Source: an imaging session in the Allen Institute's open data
# The cells that fire when the picture does not come

Most excitatory neurons in mouse visual cortex are nearly silent until the right picture appears. In this mouse a small group did the reverse. Pictures shut them down. They crept back during each half second of grey between pictures, and when a picture failed to arrive they surged to about five times their activity on a steady grey screen. These cells, called gap cells here, made up 7% of the recorded neurons and included many of those that were busiest on a blank screen.

Such a surge looks like surprise, but its timing suggests something simpler: a rebound that begins after every picture and is normally cut short by the next one. The grey intervals were busy in another way too. More than a third of the cells that did prefer a picture responded mainly after it had gone.

## The circuit and the experiment

The primary visual cortex (V1) is the main cortical recipient of signals from the eye. The neighbouring lateromedial area (LM) is one of its principal targets and sends signals back. In both, excitatory neurons carry the output, while inhibitory neurons govern when they can fire.

The mouse, a 145-day-old female, made the calcium indicator GCaMP6f in her excitatory neurons. A two-photon microscope followed 440 of them about 11 times a second in five planes: V1 at depths of 175 and 375 µm, and LM at 75, 175 and 275 µm. Nominally the three shallower planes lie in layer 2/3, the 275 µm plane near layer 4 and the 375 µm plane in layer 5. Only cells that lit up at some point were counted. "Activity" below means firing inferred from calcium signals, which misses weak responses.

She had been trained to lick when a repeating picture changed. On this day the spout was withdrawn. She had seen the eight natural pictures in just one earlier session, and had met omitted flashes in eight. For an hour, a picture appeared for 0.25 s every 0.75 s, with grey in between. Its identity changed 353 times, and 190 flashes were omitted. Five minutes of grey came before and after, and ten showings of a 30-second film closed the session.

Although there was nothing to earn, she ran for more than 99% of the time, at a median of 49 cm/s during the pictures, and covered about 2 km. Everything below therefore describes the cortex of one running mouse on one day.

## Gap cells form a larger share of the cells seen at depth

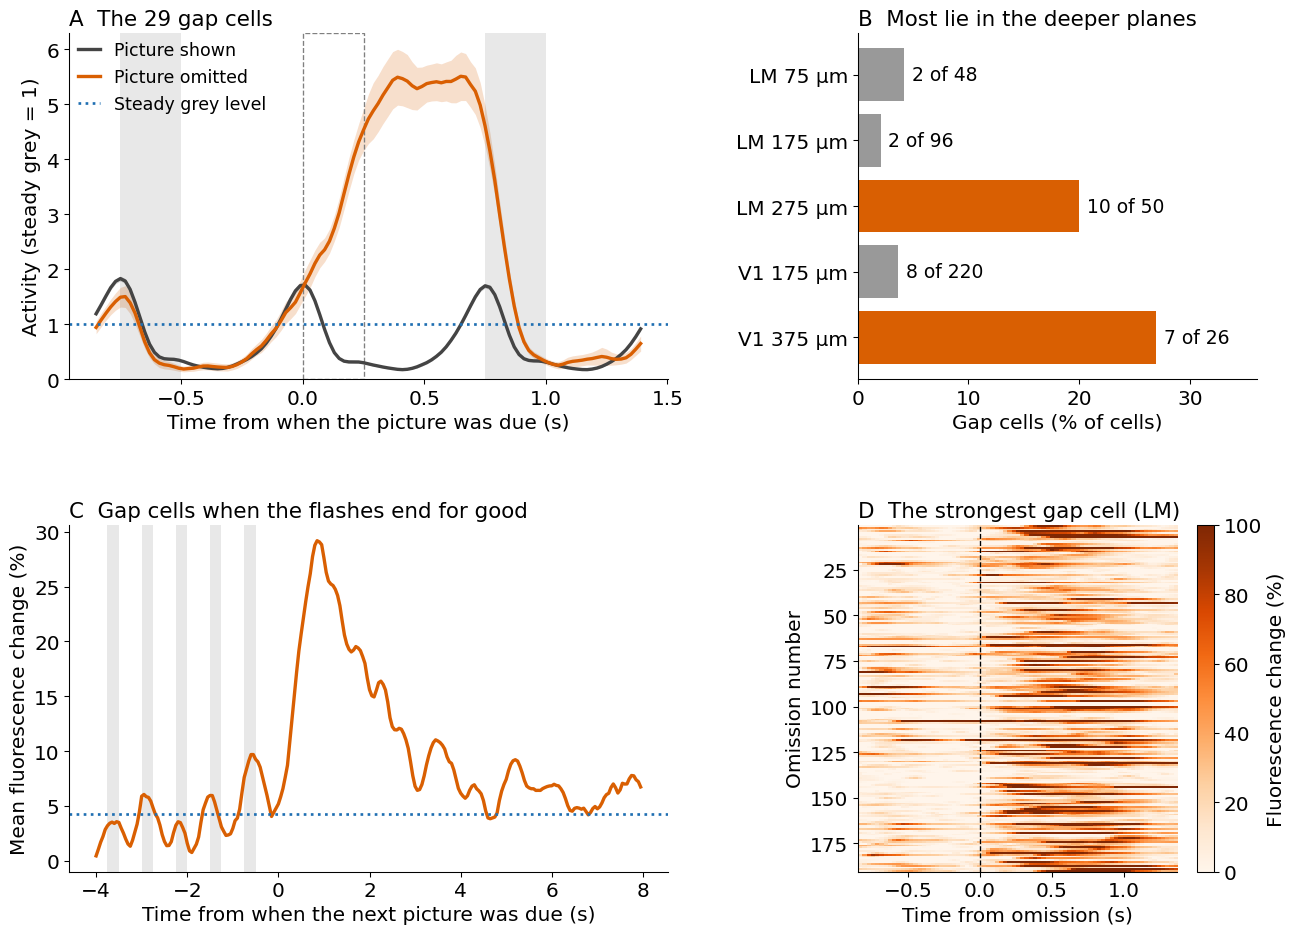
Twenty-nine cells were reliably more active after an omission than at the same moment after a picture (panel A, where grey bars mark pictures). They included 7 of 26 cells in deep V1 and 10 of 50 in the deepest LM plane, together 22%, but only 12 of the 364 cells in the three shallower planes, or 3% (panel B).

This may partly reflect which cells can be seen, since imaging at depth favours active ones. The two V1 planes held almost the same number of gap cells, but the deep one revealed far fewer other cells. Among cells frequently active over the whole session, the proportions were still 33% and 8%. Among cells equally active on steady grey, however, depth made no reliable difference. Of those that fired most often on grey, 13 of 16 deep cells and 5 of 7 shallow ones were gap cells.

A single gap cell was an unreliable witness. The median cell gave a detectable burst on 23% of omissions, and the best on 71% (panel D). But the cells fluctuated almost independently from one omission to the next, with a mean pairwise correlation of 0.01, so as a group they rarely missed. The fluorescence of cells picked using half of the omissions flagged 91 to 93% of the other half, at a threshold crossed by only 1% of ordinary flashes. Their detectable bursts alone flagged about 80%. A downstream neuron summing a few dozen such inputs could register most missing pictures.

Other work on this task found that excitatory neurons in layer 2/3 do little during omissions (Garrett and colleagues, 2020, eLife). A survey across depths found an average excitatory response only at middle depth in LM (Najafi and colleagues, 2025, iScience), though it drew on the same collection of recordings and is not independent confirmation. This session shows that such an average can come from a minority of cells, and that deep V1 can hold a similar minority. Whether they form a particular class of excitatory neuron is unknown.

## Pictures silence them, and they overshoot on release

After an ordinary flash, the group's activity fell to about a fifth of its level on steady grey, and 28 of the 29 cells dropped below their own grey level. Recovery began roughly a quarter of a second before the next flash was due. By the time that flash arrived, activity had reached 1.7 times the grey level. The picture then halved it within about 0.1 s.

When the picture was omitted, the climb already under way simply continued. It levelled off about 0.4 s after the missed onset and stayed high until the next picture ended it. The median cell reached 4.6 times its grey level, and the ratio was 4.2 to 4.5 on omissions that had played no part in choosing the cells. So these neurons do more than return to baseline when left alone.

The end of the hour showed what happens when no picture comes to stop them (panel C). In the two seconds after the first missing flash, 19 of the 29 cells fired. In 146 later two-second stretches of the same grey screen, the average was five cells and the maximum twelve. Inferred firing averaged six to seven times the grey level for 1.5 s and then returned to that level, with the fluorescence trailing behind. This happened only once, but it suggests that the surge runs out by itself.

Gap cells were also unusually active on steady grey, where they supplied 39% of the whole population's activity. A probable mechanism is that they have a standing excitatory drive which each picture overrides with inhibition. As inhibition fades they overshoot, perhaps through their own rebound currents or because other cells briefly disinhibit them.

One candidate for the second route is the class of inhibitory neurons that make vasoactive intestinal peptide (VIP). These suppress other inhibitory cells, and they ramp up between familiar pictures and through omissions in much the same way (Garrett and colleagues, 2020). The fit is imperfect, since that study found little VIP ramping with newly introduced pictures. Inhibitory cells were not recorded here, so the link is a guess.

## The surge reports a pause, with little about what is missing

A neuron that compared a prediction with reality might care which picture was missing and how firmly it was expected. The surge showed little of either. It followed all eight pictures, averaging between three and seven times the grey level. Only 3 of the 29 cells differed reliably according to the omitted picture, although with about 24 omissions per picture modest preferences could have escaped notice. Indeed, across thousands of ordinary grey intervals, the climb in 21 of them did depend on the picture just shown, typically by a factor of two to three.

The surge was about as large after a single showing of a picture as after eleven or more. It was present at the day's first omission and neither grew nor shrank reliably over the hour. Nor did the cells that prefer a picture fill it in. When their picture was omitted, they averaged 7% of their usual activity.

The mouse's running also followed the rhythm, dipping by about 1 cm/s around each flash, and during omissions she went on slowing, by about 1.7 cm/s. This does not explain the surge. Gap cells responded just as strongly on the 65 omissions during which she sped up. They showed no surge on 474 ordinary flashes during which she slowed by more than 5 cm/s. The size of the surge was unrelated to pupil size, and omissions shifted the brain sideways by less than 0.2 µm on average.

Electrical recordings in this task have likewise shown visual cortical firing that ramps straight through the time of a missing picture (Nitzan and Buzsáki, 2025, Science Advances). The simplest reading here is that gap cells track the time since the last picture. Because the rhythm never varied, this session cannot tell a fixed rebound from one whose timing was learned in training. Changing the interval would separate the two.

## A picture sets off three waves, two of them after it ends

Apart from the gap cells, 233 neurons (53% of the total) distinguished the pictures and were at least twice as active for their favourite as on steady grey. They were narrowly tuned: in 182 of them, no second picture drew even half the best response. The wider population was not simply unresponsive. Of the 178 cells in neither group, 91 followed the film reliably, so eight pictures probably just missed what they wanted.

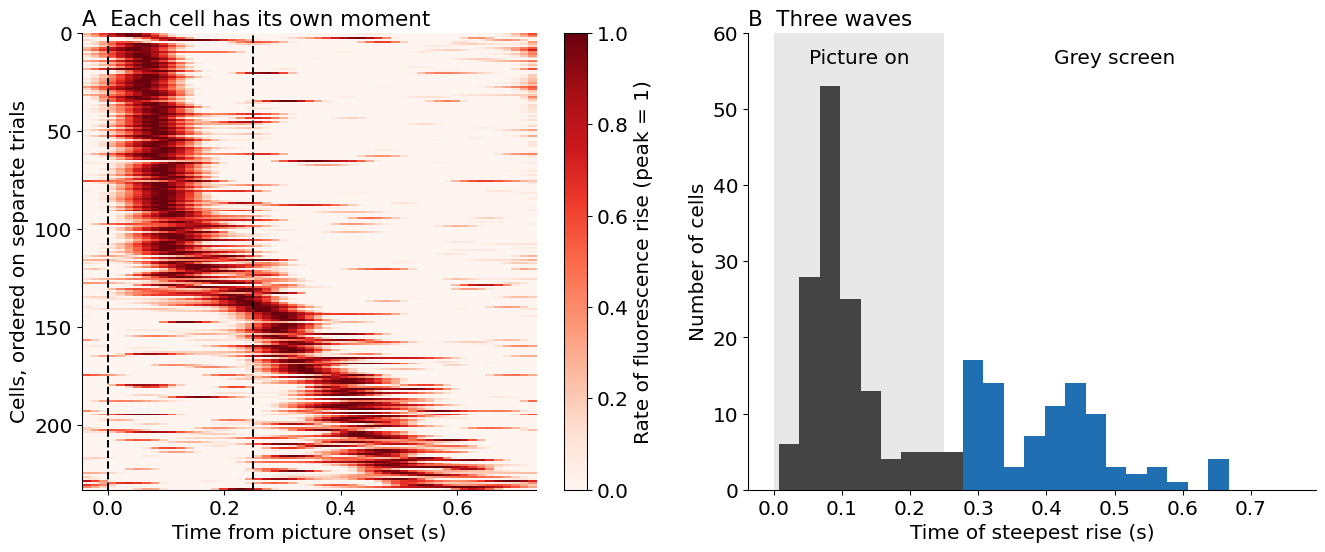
The picture cells differed sharply in when they responded to their favourite. In 125 of them, fluorescence rose fastest within 0.15 s of onset, typically at 0.09 s. Nineteen followed around the later part of the flash. The remaining 89, or 38%, rose fastest when the screen was already grey again. These formed two clusters: 34 cells at about 0.31 s, some 60 ms after the picture vanished, and 55 later cells centred on 0.45 s.

Timing was stable for a given picture. It agreed to within 0.1 s between separate halves of the trials in 88% of cells, against 39% expected by chance. But it was not fixed for each cell. Of 68 cells with repeatable timing for two pictures, 19 answered one while it was on the screen and the other after it had gone.

The late waves kept the picture's identity alive. The population identified which of the eight pictures had been shown on 94% of held-out flashes while it was on the screen. It still did so on 74% between 0.15 and 0.45 s after it had gone, where chance is 12.5%. This was not just the afterglow of the indicator in early cells, because accuracy was 69% without them. The trace was short-lived, however. When an omission prolonged the grey, accuracy fell to 21%.

The second wave has the timing of a classical off response, since removing a picture is itself a change of contrast. The third comes about 0.2 s after the offset and may involve rebound or recurrent excitation. Delayed, stimulus-selective reactivation is known in mouse V1 after briefly flashed gratings (Funayama and colleagues, 2015, PLoS Biology), but it lasts about 2 s and was not evident after flashes longer than 0.2 s, so it may be a different process. With only one flash duration, the present session cannot show whether the third wave is timed from the picture's start or its end.

Late cells were found in both areas, making up roughly 30 to 50% of the picture cells in four planes. The exception was the shallowest LM plane, where only 2 of 27 were late.

## Repetition weakens some cells and builds up others

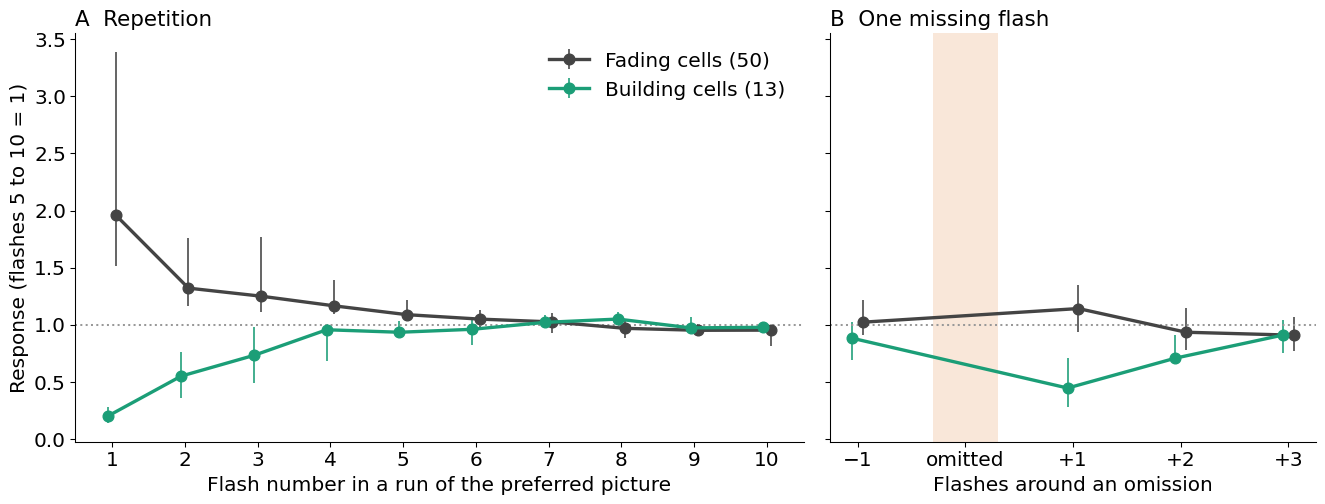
The first flash of a changed picture usually evokes more activity than its repeats, and it did here. The neuropil, the mesh of axons and dendrites between the cell bodies, responded 2.0 to 2.5 times as strongly to a change as to later repeats in every plane. Changes produced no measurable alteration in running speed and no reward.

Individual cells went both ways (the figure shows fluorescence responses, as medians and the middle half of cells). Fifty clearly faded: their first response was about twice their settled one, or five times in inferred firing, and most of the drop came by the second flash. Thirteen clearly built up. These began at a fifth of their settled response and needed four flashes, a little over two seconds, to reach it. The remaining 170 picture cells showed no change firm enough for either group. Picking the clearest cases exaggerates the effects, but both held on separate trials, where cells picked by a looser rule gave first responses of about 1.8 and 0.5 times their settled level.

One missing flash affected the two groups differently. The fading cells recovered only a little, to 1.14 times their settled response. The building cells lost more than half of theirs, falling to 0.44. All 13 dropped below their settled level, and the group took two further flashes to climb back. Whatever supports the build-up is largely lost in 1.25 s of grey, while most of the fading outlasts that pause. Some neurons therefore respond best to a picture that has just arrived, and others to one that keeps returning without a break.

The balance varied by site. In the shallowest LM plane, 19 of 27 picture cells faded and none built up. In shallow V1, 20 of 124 faded and 8 built up.

Opposite forms of adaptation are known in mouse V1 during sustained stimulation, where they reflect the balance between different inhibitory inputs (Heintz and colleagues, 2022, Nature Communications). A plausible account here is that building cells are held down by inhibition that itself tires with repetition and recovers during a pause. Consistent with a stronger volley after a pause, the neuropil response rose by about a quarter following an omission. Short-lived strengthening of the building cells' own excitatory synapses would fit as well. Leftover calcium may also magnify the build-up, which was weaker, though still present, after flashes that drew no detectable burst.

## Three LM cells almost never missed

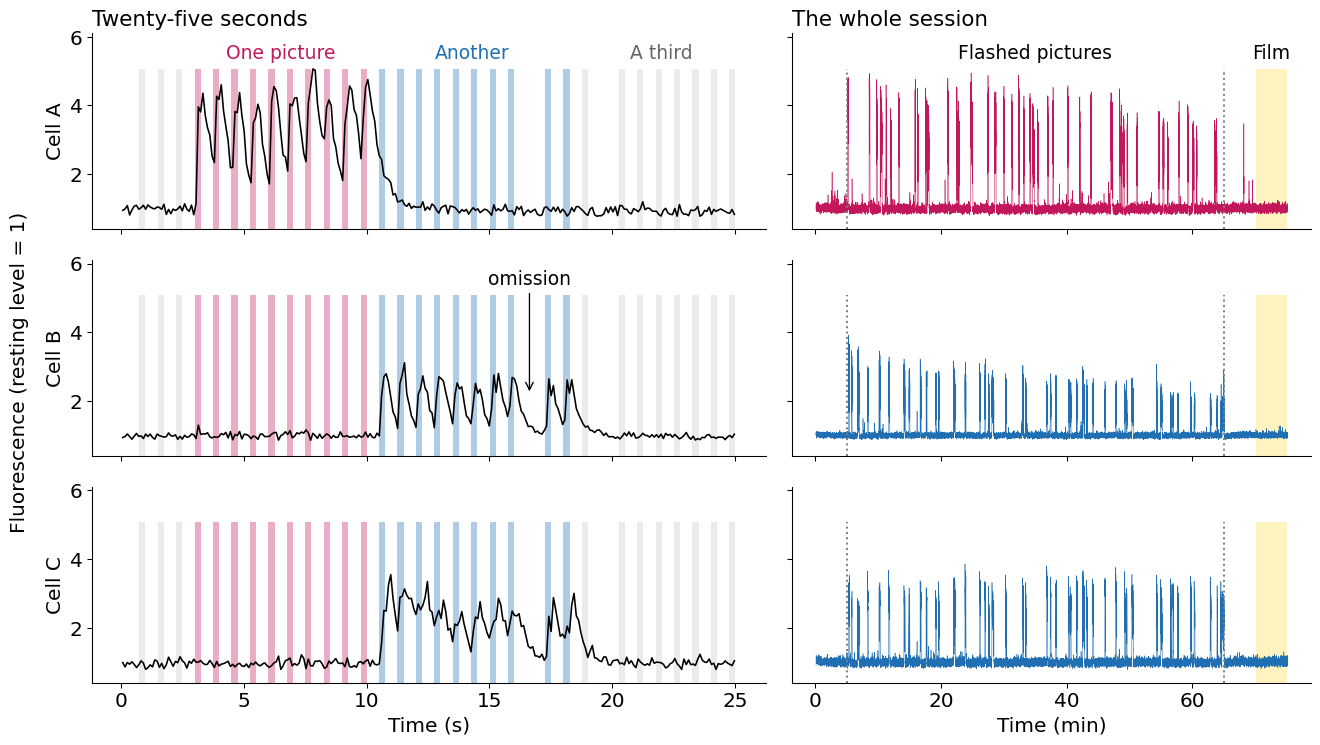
The typical picture cell gave a detectable burst on only 9% of the flashes of its favourite picture. Three cells in the shallowest LM plane were of a different order. Cell A responded to all 570 flashes of one picture. Cells B and C each responded to 594 of the 595 flashes of another. The next most reliable cell in the whole recording managed 74%.

Their raw fluorescence rose to between 2.6 and 3.9 times its resting level, so the responses owe nothing to background correction. Their inferred activity for the favourite picture was more than a hundred times that for the runner-up. Together, these 3 of 48 cells produced 70 to 85% of the inferred activity in their plane during the pictures, and about half of its bursts. Cells B and C lay about 350 µm apart and had differently shaped responses, so they were not one neuron counted twice.

None of the three gave a substantial response to the film, although cell A produced a few spontaneous bursts on the grey screen. Judged by the film alone, the most strongly driven neurons in this recording would have passed for silent. Their peaks changed by 10% or less over ten repeats, which may partly reflect saturation of the indicator. Over the hour, cell B weakened from 3.0 to 2.2 times its resting level, while cell C held steady.

Such all-or-none behaviour would arise if one picture happened to match a cell's inputs closely enough to push it far past threshold, while everything else left it below. Whether chance or recent experience of these pictures produced the match cannot be told from a single day.

## What the circuit does with a rhythm

In this mouse, each flash engaged a succession of largely different excitatory cells. Selective cells marked the picture's arrival, others marked its departure, and a third set carried its identity a few tenths of a second into the grey. As that trace faded, a small group that rebounded after all eight pictures began to rise until the next flash silenced it. An omission let this last stage run on. The result was a dependable signal that something was missing, and nothing observed here requires the circuit to have predicted what that something was.

